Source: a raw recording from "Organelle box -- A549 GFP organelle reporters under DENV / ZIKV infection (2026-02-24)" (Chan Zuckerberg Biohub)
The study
Live A549 human lung adenocarcinoma cells, each well carrying one GFP-tagged organelle marker, were imaged in 3D every 6 h on a spinning-disk confocal in four conditions: two uninfected replicate wells, one Dengue-virus-infected well and one Zika-virus-infected well. The collection allows organelles to be compared with and without infection.

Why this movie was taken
It is one uninfected field from well A1, a control for infected fields with the same marker, layout and fixed contrast. Left: GFP-tagged MAP4, a microtubule marker, as a maximum projection that may not span the cells' whole depth (gamma 0.7; the brightest parts can saturate). Right: label-free phase of the same field, one plane. There are 4 frames, at 0, 6, 12 and 18 h after the first; filming began a few hours after virus was added to the infected wells. Scale 0.352 µm per pixel. Cells can move, divide or detach unseen between frames. Bleaching, drift and focus are not corrected. Fields of one well may overlap and are not independent replicates. The field was not chosen for what it shows.

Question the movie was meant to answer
Without virus, how do the MAP4 signal, cell shape and cell number look over 18 h, and what, if anything, changes?

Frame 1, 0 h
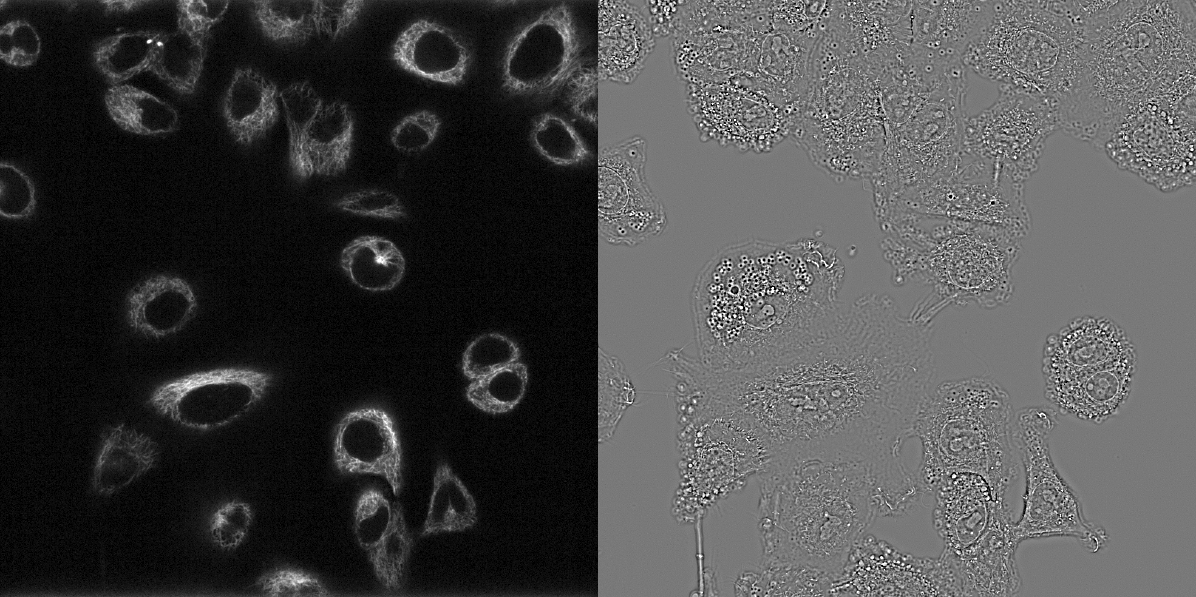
These are A549 lung adenocarcinoma cells, whose microtubules shape the cytoplasm, carry organelles and vesicles, and rebuild as a spindle at division. MAP4 binds along microtubules and stabilises them, so GFP-MAP4 reports the polymer network; in other work, phosphorylation at mitosis lowers its microtubule affinity (PMC12830715). Zika gathers microtubules into a cage around its replication compartment, with the centrosome at its core (PMC8699624), so this uninfected field tests how much network, shape and number change through ordinary growth and migration.

At the start the cells are mostly in interphase: MAP4 marks fine filaments that wrap dark, MAP4-free nuclei, and no clear spindle is visible. One division is probably just finishing, however. Between two touching cells near the upper edge lie two intense MAP4 spots about 4 µm apart with a gap between them, the pattern of microtubule bundles flanking a midbody; paired centrosomes are less likely, because no filaments clearly fan from them. Cells sit in loose islands, with about a third of the substrate open. Phase shows thin, spread margins well beyond the MAP4 signal, probably because the projection misses the flattest cytoplasm, so the cages do not outline whole cells. The cells vary: one is broad and flat, one is packed with large vesicles of unknown content, and another is drawn out into a tapering process. In one central cell, filaments radiate from a bright focus beside the nucleus, probably its centrosome; this could be interphase or preparation for mitosis. Two closely apposed nuclei share one rounded phase outline, either recent daughters or a binucleate cell.

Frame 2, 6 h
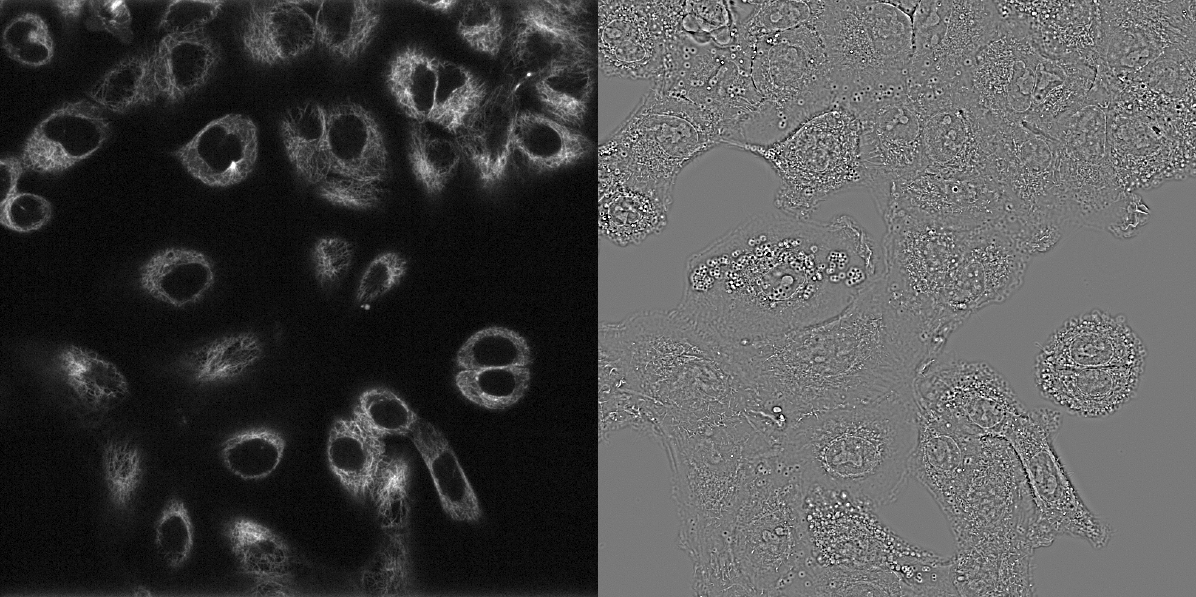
The uninfected cells keep proliferating and migrating, and their interphase microtubule network persists through it. One division is caught near completion: between two cells at the upper right, two intense MAP4 rods about 6 µm apart, joined by a faint strand, form an intercellular bridge with its midbody gap, while interphase filaments already fill the cells around it. A rounded cell cut by the upper edge holds a dense MAP4 bar and bulges into smooth blebs. This could be cytokinesis, when the cortex weakens at the cell poles, but a dying cell can bleb too. Nearby, two nuclei now meet across one thin straight MAP4 line where a single large nucleus lay before, perhaps another pair of daughters.

The central cell with the bright perinuclear focus has probably divided: two smaller MAP4 cages now sit near its place, with tiny MAP4-rich remnants beside one, perhaps midbody material. That favours preparation for mitosis at 0 h, though its spindle was not caught and 6 h allows cells to swap places unseen. Another cell now has a similar focus set in a nuclear notch, so such foci recur here without virus.

Phase shows the lower-left cells spread into a more continuous sheet, probably by actin-driven protrusion, and open substrate falls from about a third to a fifth of the field. The tapered cell has elongated alongside its neighbour. The vesicle-packed cell stays spread and attached, so its vesicles have not led to visible death. The rounded pair remains together, with MAP4 between its nuclei and a phase line there; adhering daughters and a binucleate cell both remain possible. Visible cages rise from about 30 to 40, but migration and changing cell height could contribute besides division.

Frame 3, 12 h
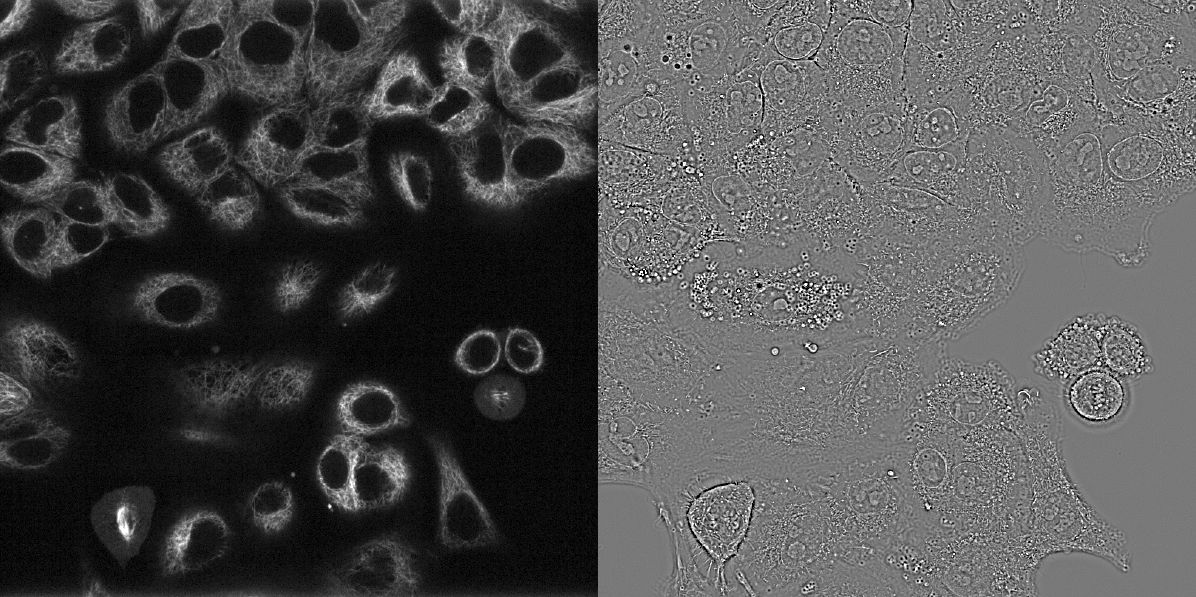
The uninfected cells are now caught in mitosis. In two cells, one fully round and the lower-left one drawn up into a teardrop, MAP4 has left the interphase cage for a compact spindle. The lower-left spindle is a dense bundle about 13 µm long; the one beside the former pair is fainter, and phase shows a bar of chromosomes across it, as at metaphase. The rest of their cytoplasm holds a diffuse, filament-free MAP4 haze well above the surrounding background, as expected if interphase microtubules disassemble and phosphorylation weakens MAP4 binding. Thin phase fibres trail from the lower-left cell, probably retraction fibres that keep it anchored.

The rounded pair is now a trio: two small interphase cells touching the mitotic one. This favours two adhering cells over one binucleate cell, with one probably already divided and the other following, though a newcomer is possible. The cell with the notched nucleus and bright focus is no longer recognisable; two adjoining cages lie near its place, perhaps its daughters.

Division, spreading and migration have together closed much of the upper gap, leaving about an eighth of the whole field open. The blebbing cell at the upper edge is gone from view, replaced by spread interphase cells; division followed by re-spreading, loss or movement out of the field would each fit. The vesicle-packed cell is narrower, probably crowded by neighbours, but still attached. Elsewhere, interphase filaments persist.

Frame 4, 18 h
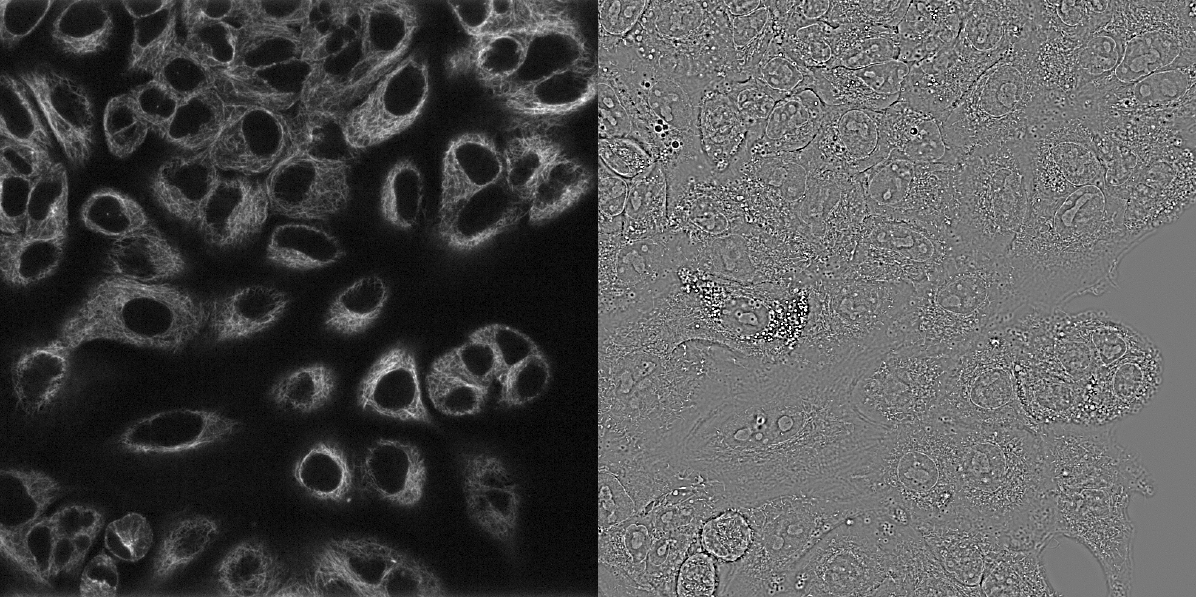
The uninfected cells complete divisions and rebuild interphase microtubules. The trio is now four nuclei in filamentous MAP4 cages, as expected if its mitotic cell divided. The cluster has lost its tight rounding and meets the advancing sheet, so daughters re-spread within 6 h.

Near the former lower-left spindle lie two touching rounded cells, each only about 13 to 17 µm across. Both already have a dark, MAP4-free zone, probably a re-formed nucleus, beside their brightest MAP4; in one, filaments fan from a focus at the edge of this zone. They are probably new daughters leaving mitosis, rebuilding arrays before they flatten. Mitosis usually takes about an hour, so they may come from another cell, unless the first was delayed. Beside them, one MAP4 network surrounds several small dark compartments. Phase shows at least two separate nuclear outlines with nucleolus-like bodies inside, so this is perhaps a multinucleate or lobed cell, or crowded small cells that could include the earlier spindle's daughters.

The vesicle-packed cell survives, its vesicles now gathered at either side of its nucleus, and its MAP4 network is visible farther out. Two cells that showed only filaments now show nuclei, so focus or cell height affects cage appearance.

Over 18 h, then, visible cages roughly double, from about 30 to 60 or more, and open substrate falls from about a third to under a tenth, without visible widespread death. MAP4 brightness within the labelled network stays nearly level, so the field brightens mainly because more of it is covered. MAP4 reorganises mainly with division, giving the infected fields a changing baseline.

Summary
In these uninfected A549 cells, microtubules form an interphase network that GFP-MAP4 marks around dark nuclei, and each division replaces that network with a spindle. At 0 h, cells in interphase sat in loose islands, one with a bright MAP4 focus beside its nucleus, probably a centrosome, and one touching pair with twin MAP4 spots that suggest a midbody. By 6 h, two smaller MAP4 cages near the first cell's place suggested it had divided, a clear intercellular bridge joined two other cells, and neighbours spread into a more continuous sheet. At 12 h, two cells that had drawn up held MAP4 in spindles over a diffuse cytoplasmic haze, as expected when interphase microtubules disassemble and mitotic phosphorylation weakens MAP4 binding (PMC12830715). One of them, with a metaphase-like plate, touched two interphase cells. By 18 h, that trio had become four nuclei in filamentous cages and had met the sheet, so its daughters had probably rebuilt interphase arrays. Near the other spindle's position, two touching round cells with re-forming nuclei and MAP4 arrays looked like new daughters, perhaps from a different mother. Division, spreading and migration together cut open substrate from about a third of the field to under a tenth.

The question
The movie answers partly. Without virus, most cells keep a filamentous MAP4 cage in all four frames; the clearest reorganisations are the bridge at 6 h, the mitotic cells at 12 h and the rounded pair at 18 h. Cells spread, join and crowd while rounding transiently for division. Visible MAP4 cages rise from roughly 30 at 0 h to about 40, 55 and 65, without widespread death; one blebbing cell at the edge at 6 h could be dividing or dying. Division contributes, but immigration and changing focus prevent a true growth rate, and 6 h gaps hide most mitoses and any lost cells. Total MAP4 signal roughly doubles because it covers more of the field (about 20% to 47%), while brightness within the labelled area changes by less than a tenth. Three other uninfected fields also close their gaps, but their MAP4 coverage grows less and their labelled areas dim by about 10 to 20%, so fields differ without virus. Bleaching and focus are uncorrected, so these trends do not measure MAP4 per cell. This movie alone cannot establish a viral effect.

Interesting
First, the isolated pair, apposed from 0 to 6 h, becomes a trio with one mitotic cell at 12 h and four nuclei at 18 h. This could be a small clone whose sisters divide at different times. I am moderately confident; a newcomer or binucleate cell is possible. Imaging every 10 minutes with nuclear and membrane labels would settle the lineage.

Second, the vesicle-packed cell persists for 18 h while its vesicles redistribute beside its nucleus. They could be lipid droplets, swollen endolysosomes or lamellar-body-like organelles. Its persistence is fairly clear, but their identity is unknown. Neutral-lipid and lysosomal dyes, then electron microscopy, would distinguish them. Such vesicles could mimic an infection phenotype.

Third, at 18 h one MAP4 network surrounds several small dark compartments beside the rounded pair, and phase shows at least two nuclear outlines there. It could be a multinucleate or micronucleated cell after faulty division, or crowded small cells. My confidence is low. DNA, lamin and membrane staining in 3D would separate these.

